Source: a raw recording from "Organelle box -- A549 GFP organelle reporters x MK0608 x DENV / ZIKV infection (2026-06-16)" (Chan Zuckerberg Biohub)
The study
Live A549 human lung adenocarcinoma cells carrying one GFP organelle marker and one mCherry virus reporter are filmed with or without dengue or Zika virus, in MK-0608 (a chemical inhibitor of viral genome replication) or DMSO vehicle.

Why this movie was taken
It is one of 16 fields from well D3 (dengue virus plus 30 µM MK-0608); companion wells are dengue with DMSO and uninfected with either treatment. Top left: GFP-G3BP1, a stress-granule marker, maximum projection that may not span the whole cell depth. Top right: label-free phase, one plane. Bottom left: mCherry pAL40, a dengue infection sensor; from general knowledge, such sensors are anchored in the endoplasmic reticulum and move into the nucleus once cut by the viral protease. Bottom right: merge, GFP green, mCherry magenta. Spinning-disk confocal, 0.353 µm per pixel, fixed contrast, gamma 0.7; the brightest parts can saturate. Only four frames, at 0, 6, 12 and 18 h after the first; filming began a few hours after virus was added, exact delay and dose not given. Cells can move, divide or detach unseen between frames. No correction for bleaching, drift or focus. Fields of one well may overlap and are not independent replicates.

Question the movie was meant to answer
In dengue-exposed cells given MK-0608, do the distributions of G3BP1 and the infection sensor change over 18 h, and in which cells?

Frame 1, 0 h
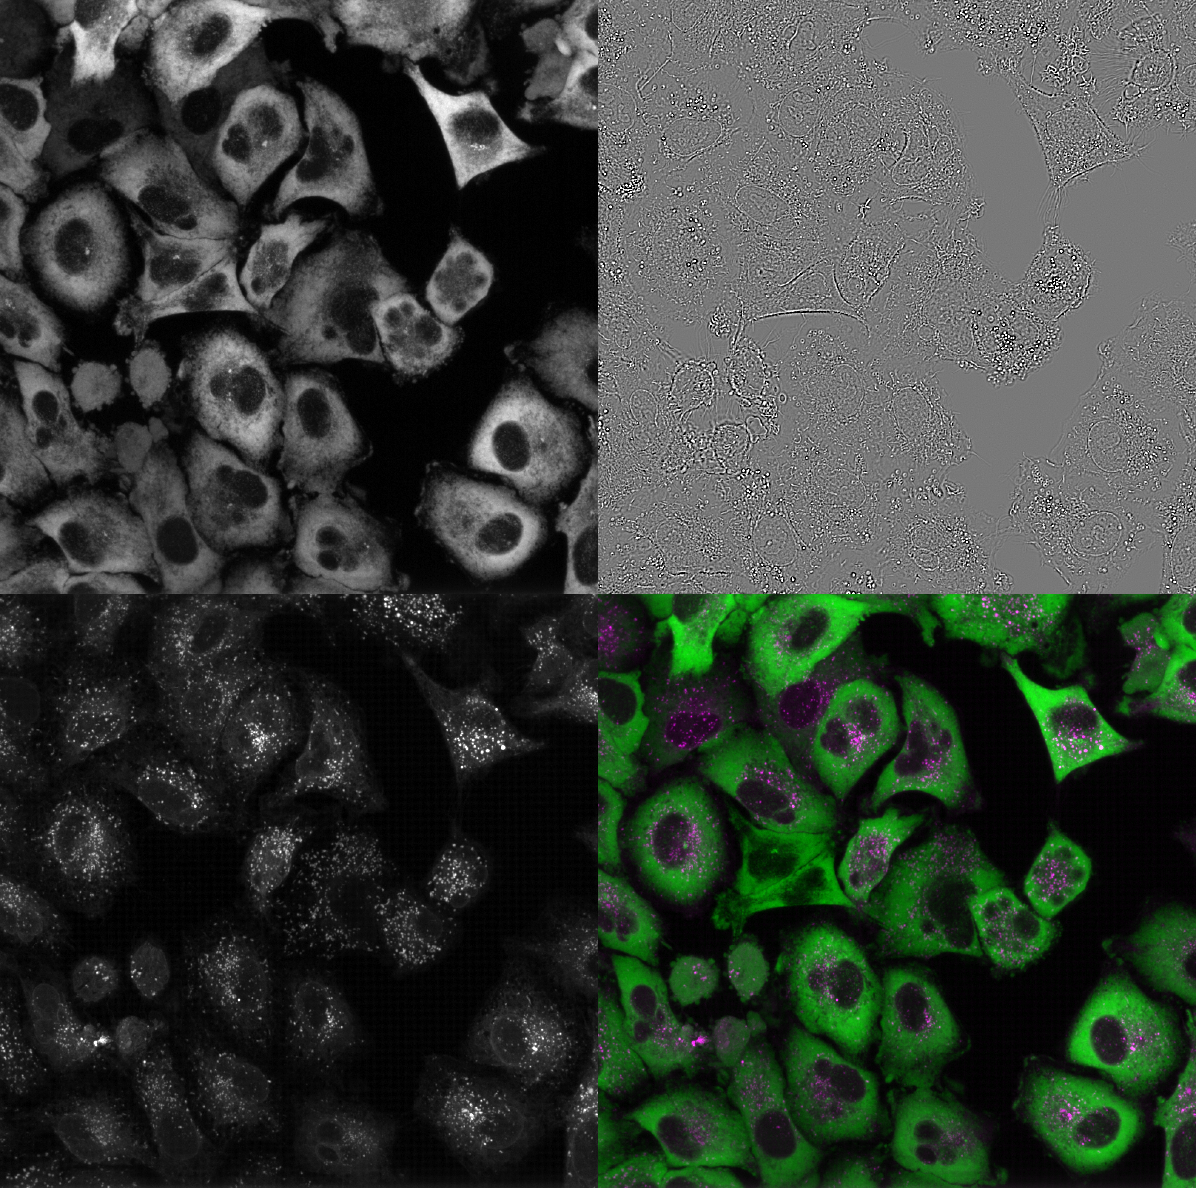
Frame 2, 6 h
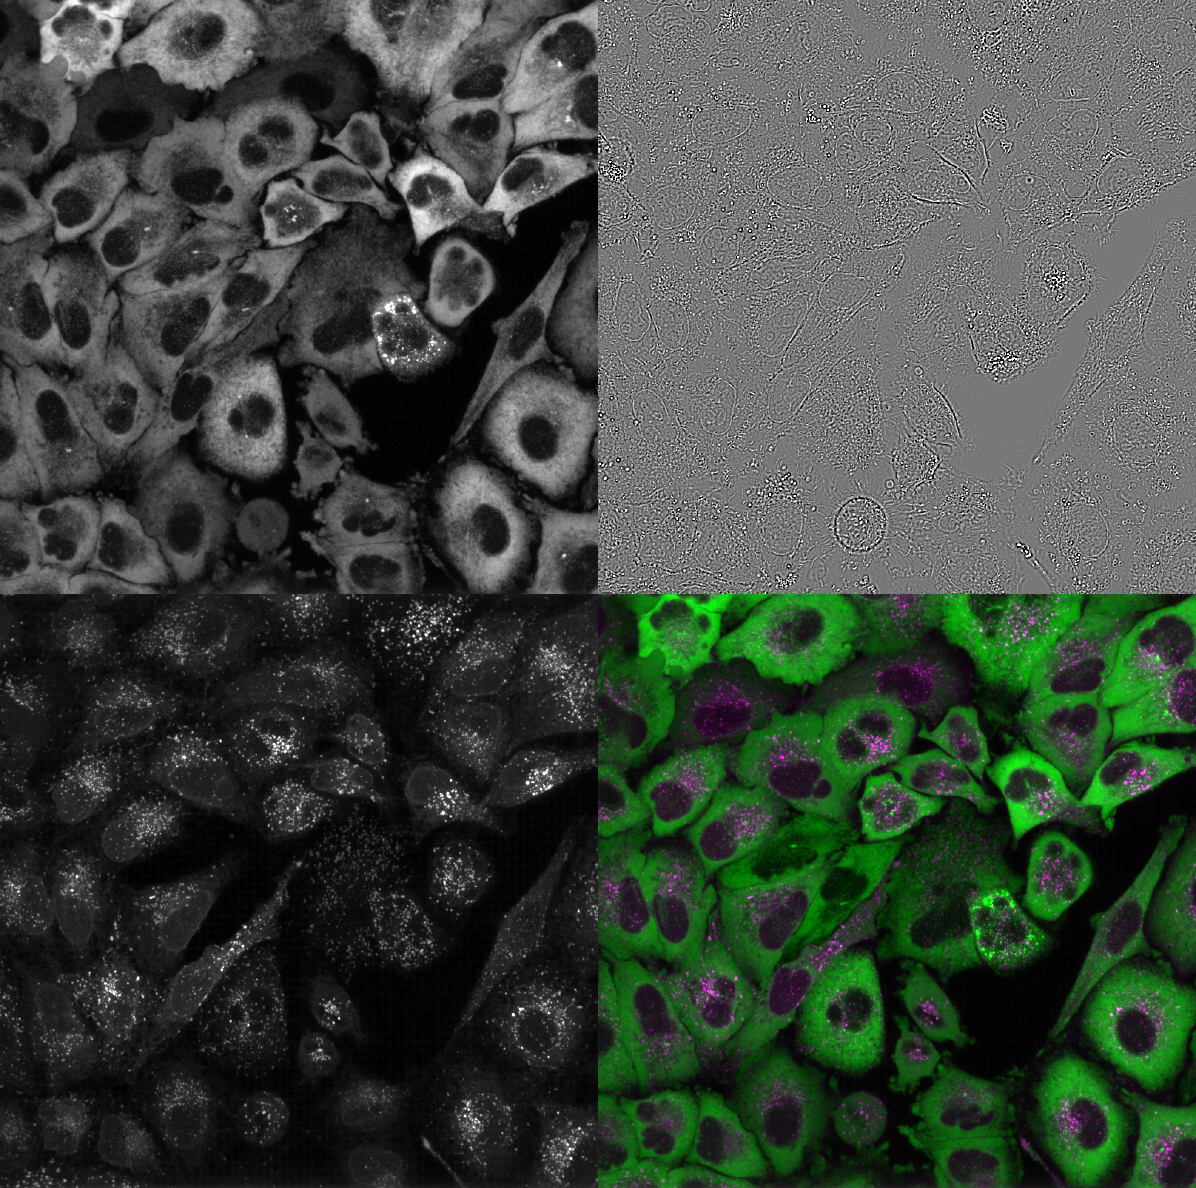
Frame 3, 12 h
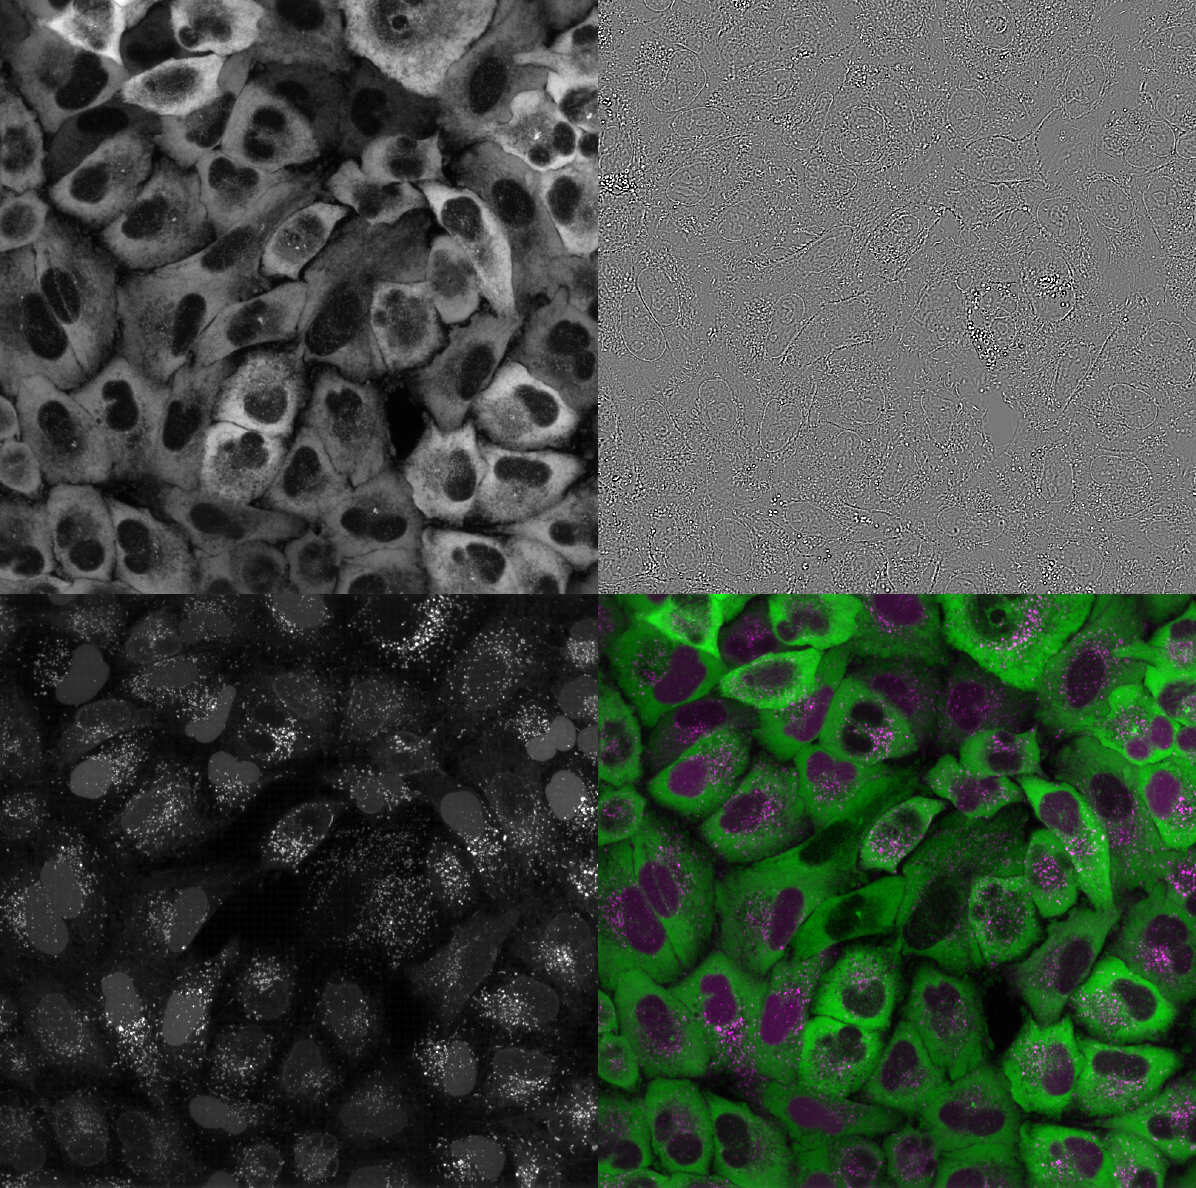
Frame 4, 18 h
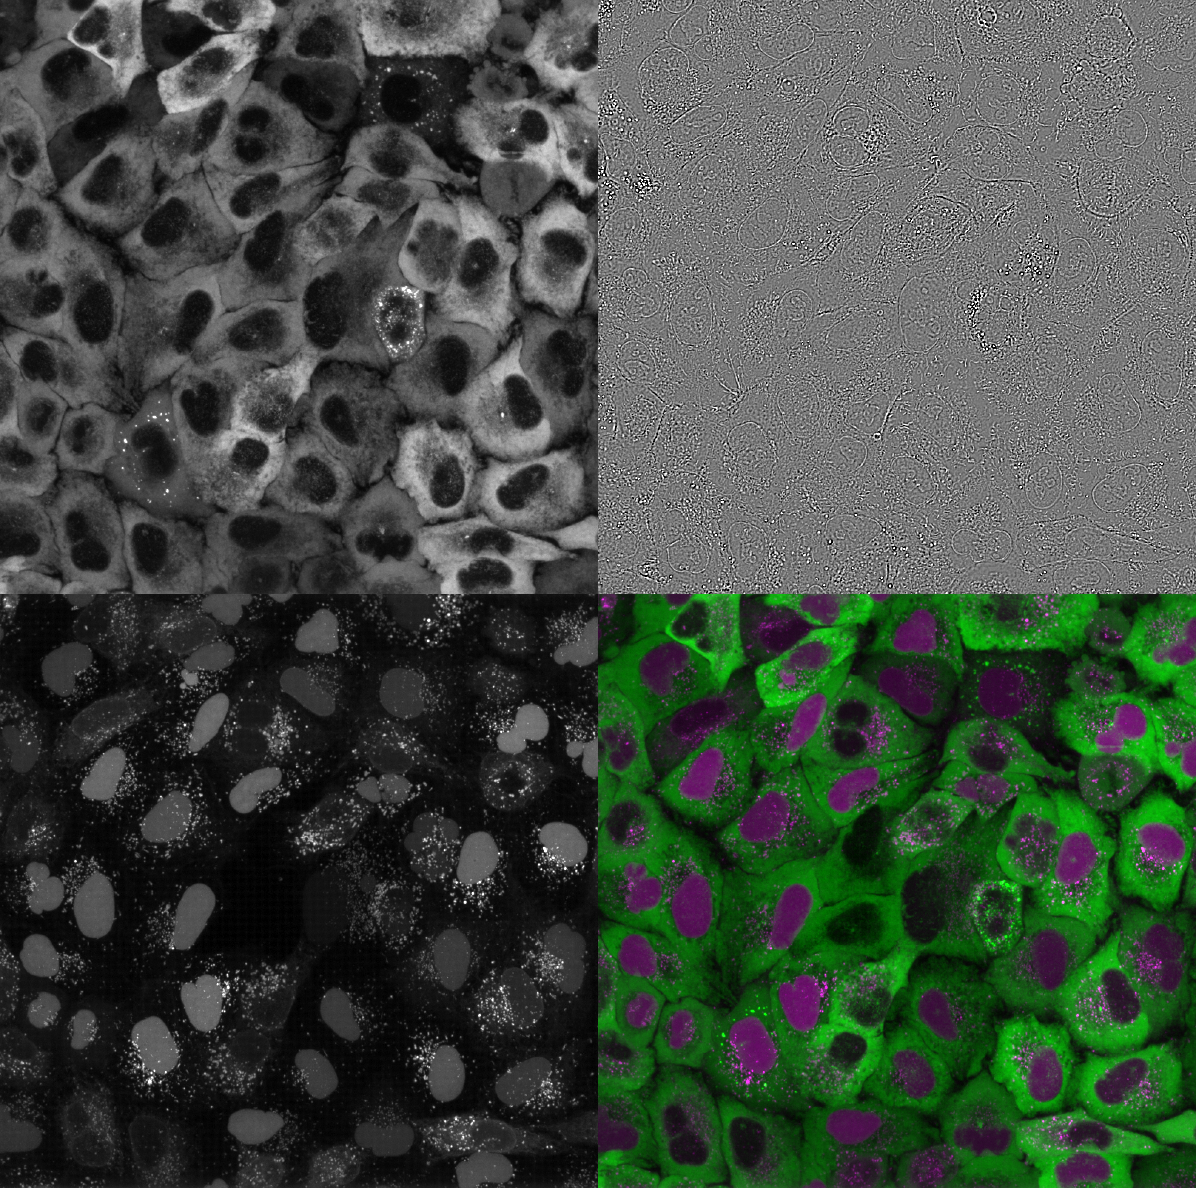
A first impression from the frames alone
G3BP1 foci in one multinucleate cell appear, clear and return, and cell contraction seems to follow the same cycle. Frames: G3BP1 is mottled at 0 h, packed into bright foci at 6 h, finely speckled at 12 h and in dense foci again at 18 h. The cell looks compact in both granule frames and broader at 12 h, while its smooth neighbours do not cycle. Knowledge: stress granules can oscillate in flavivirus- or HCV-infected cells, and translational arrest is reversible. Inference: a recurring stress may stall translation and also loosen adhesion or raise contractility. Alternatively, rounding may concentrate G3BP1 and make foci look denser in a maximum projection. The nuclei are at most faintly sensor-positive, so the driver may be damage in an abnormal polyploid cell, or viral RNA sensed without much protease.

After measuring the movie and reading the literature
Stress-granule-like spots come, go and return once
In a dengue-exposed, drug-treated culture, one cell with several nuclei gathered a stress-granule protein into bright spots at 6 h, looked smooth at 12 h and had spots again at 18 h, but it was clearly smaller only at 18 h, so the proposed shape cycle is not supported.

G3BP1 is normally spread through the cytoplasm and condenses into stress granules when translation initiation stalls. What follows rests on one cell, four frames and no marker of translation; stress-granule identity, viral cause and mechanism are untested.

That multinucleate cell has foci at 6 h, none visible at 12 h, and foci again at 18 h. The share of its GFP in foci is 0.08, 0.25, 0.04 and 0.22 at 0, 6, 12 and 18 h, and moving the outline does not change this. A smooth multinucleate neighbour scores 0.04 or less, so 12 h is background. At 6 h the diffuse pool falls while total GFP is nearly unchanged, as redistribution requires. An independent detector finds the cell at 6 and 18 h only, and the foci do not follow the red puncta. Place, neighbours and vesicles argue for one cell throughout.

Could the maximum projection have made it? It is unlikely to have created the foci at 6 h. It could have hidden them at 12 h if the cell left the imaged slab. Blurring the 6 h frame shows that defocus above 3 px would be needed, while neighbours keep detail, but this is not excluded; if so, there was one sustained episode.

The contraction cycle is not supported. Area is 607, 583, 609 and 374 um2: clear shrinkage in one of two granule frames, when the field was nearly confluent and part of the cell may be hidden. A threshold-based area dips 12% at 6 h.

Dispersed granules occur in three cells here and four in one dengue-DMSO field, but in none of three uninfected fields, nor in a second field of this same well. One of those seven cells recurs; most others first appear in the last frame. The link to dengue is suggestive only. The target's nucleus shows no sensor rise at 6 h and a faint one at 18 h, 0.043 against 0.115 in a granule-free neighbour. Four of the other six granule cells have sensor-positive nuclei and two show no reporter. Damage in an abnormal cell remains a serious rival, although the adjacent multinucleate cell forms no foci, so several nuclei alone do not suffice.

The record reports no result and has no paper. The kind of event is known: Roth et al. say dengue in Huh7 'induced few sporadically oscillating SGs', citing Ruggieri 2012, which I could not open. In A549, dengue raises PKR-dependent eIF2alpha phosphorylation mostly after 12 h. What is left as new is one example in A549 under a replication inhibitor, with an early first episode. Four frames give no period. Imaging every few minutes with full stacks and eIF3 or poly(A) staining, and the same count across all uninfected fields, would decide it.

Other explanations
1. Non-viral injury in an abnormal, vesicle-laden multinucleate cell: about 35%. For: earliest granules of any cell in six movies, faint sensor, dense phase vesicles. Against: the adjacent multinucleate cell with similar vesicles has no foci in 4 of 4 frames, and cells with several or lobed nuclei in uninfected fields show only small perinuclear puncta (by eye, not counted).
2. Granules persisted at 12 h but were missed because the cell left the projected slab or was out of focus: about 12%. For: maximum projection may not span the cell, nuclei veiled at 12 h, and field sharpness somewhat lower. Against: blur above 3 px would be needed, and neighbours stay detailed. This would turn two episodes into one sustained episode.
3. Rounding or projection creates the foci: 5%. For: smaller area at 18 h. Against: strong foci at 6 h at nearly unchanged area, and a falling diffuse pool.
4. Different cells at 6 and 18 h: 5%. For: 6 h gaps, nuclei rearranged. Against: place, neighbours and vesicles.
5. Red bleed-through: under 3%.
6. Another G3BP1 body, such as an RNase L-dependent body: about 15%, overlapping the main reading.
Granule-contraction coupling: not supported; clear shrinkage in 1 of 2 granule frames, in one cell.

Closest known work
Nearest opened: PMC5225315 (Roth 2017; passages read). It says the group's earlier work found dengue infection of Huh7 cells 'induced few sporadically oscillating SGs', and itself detects no eIF3B granules in dengue-infected Huh7. Same: rare recurring granules with dengue. Different: Huh7, no MK-0608, no multinucleate cell. Left as new: one example in A549 under the inhibitor, with a first episode before any sensor rise.
PMC3873964 (Ruggieri 2012, the work cited there): attempted, not in the open collection; known here only by title and citation.
PMC10653888 (passages opened): in A549, DENV4 and ZIKV raise PKR-dependent p-eIF2alpha after 12 h, peaking at 24 h. Same cell line and a plausible driver; no granule cycling in the passages read.
PMC6613768 (search abstract only): ZIKV disrupts arsenite-induced granules.
PMC13426940 (search abstract only): RNase L-dependent bodies as an alternative.
Searches for multinucleate cells and for contraction found no match.

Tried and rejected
A looser detector flagged cell edges and ordinary perinuclear puncta everywhere; replaced by a stricter one, which still gives small clusters of up to 11 peaks in uninfected cells. Granule cells were therefore taken as clusters of 13 or more peaks, a cut chosen after looking. The sensor-area fraction also passes perinuclear sensor clusters in uninfected fields, so it was not used. The first window on the second multinucleate cell was misaligned and was redone. In C3_15 at 18 h some foci lie in regular rows, possibly an artefact, so persistence there is not claimed. A paper recalled from memory was not found and is not cited.

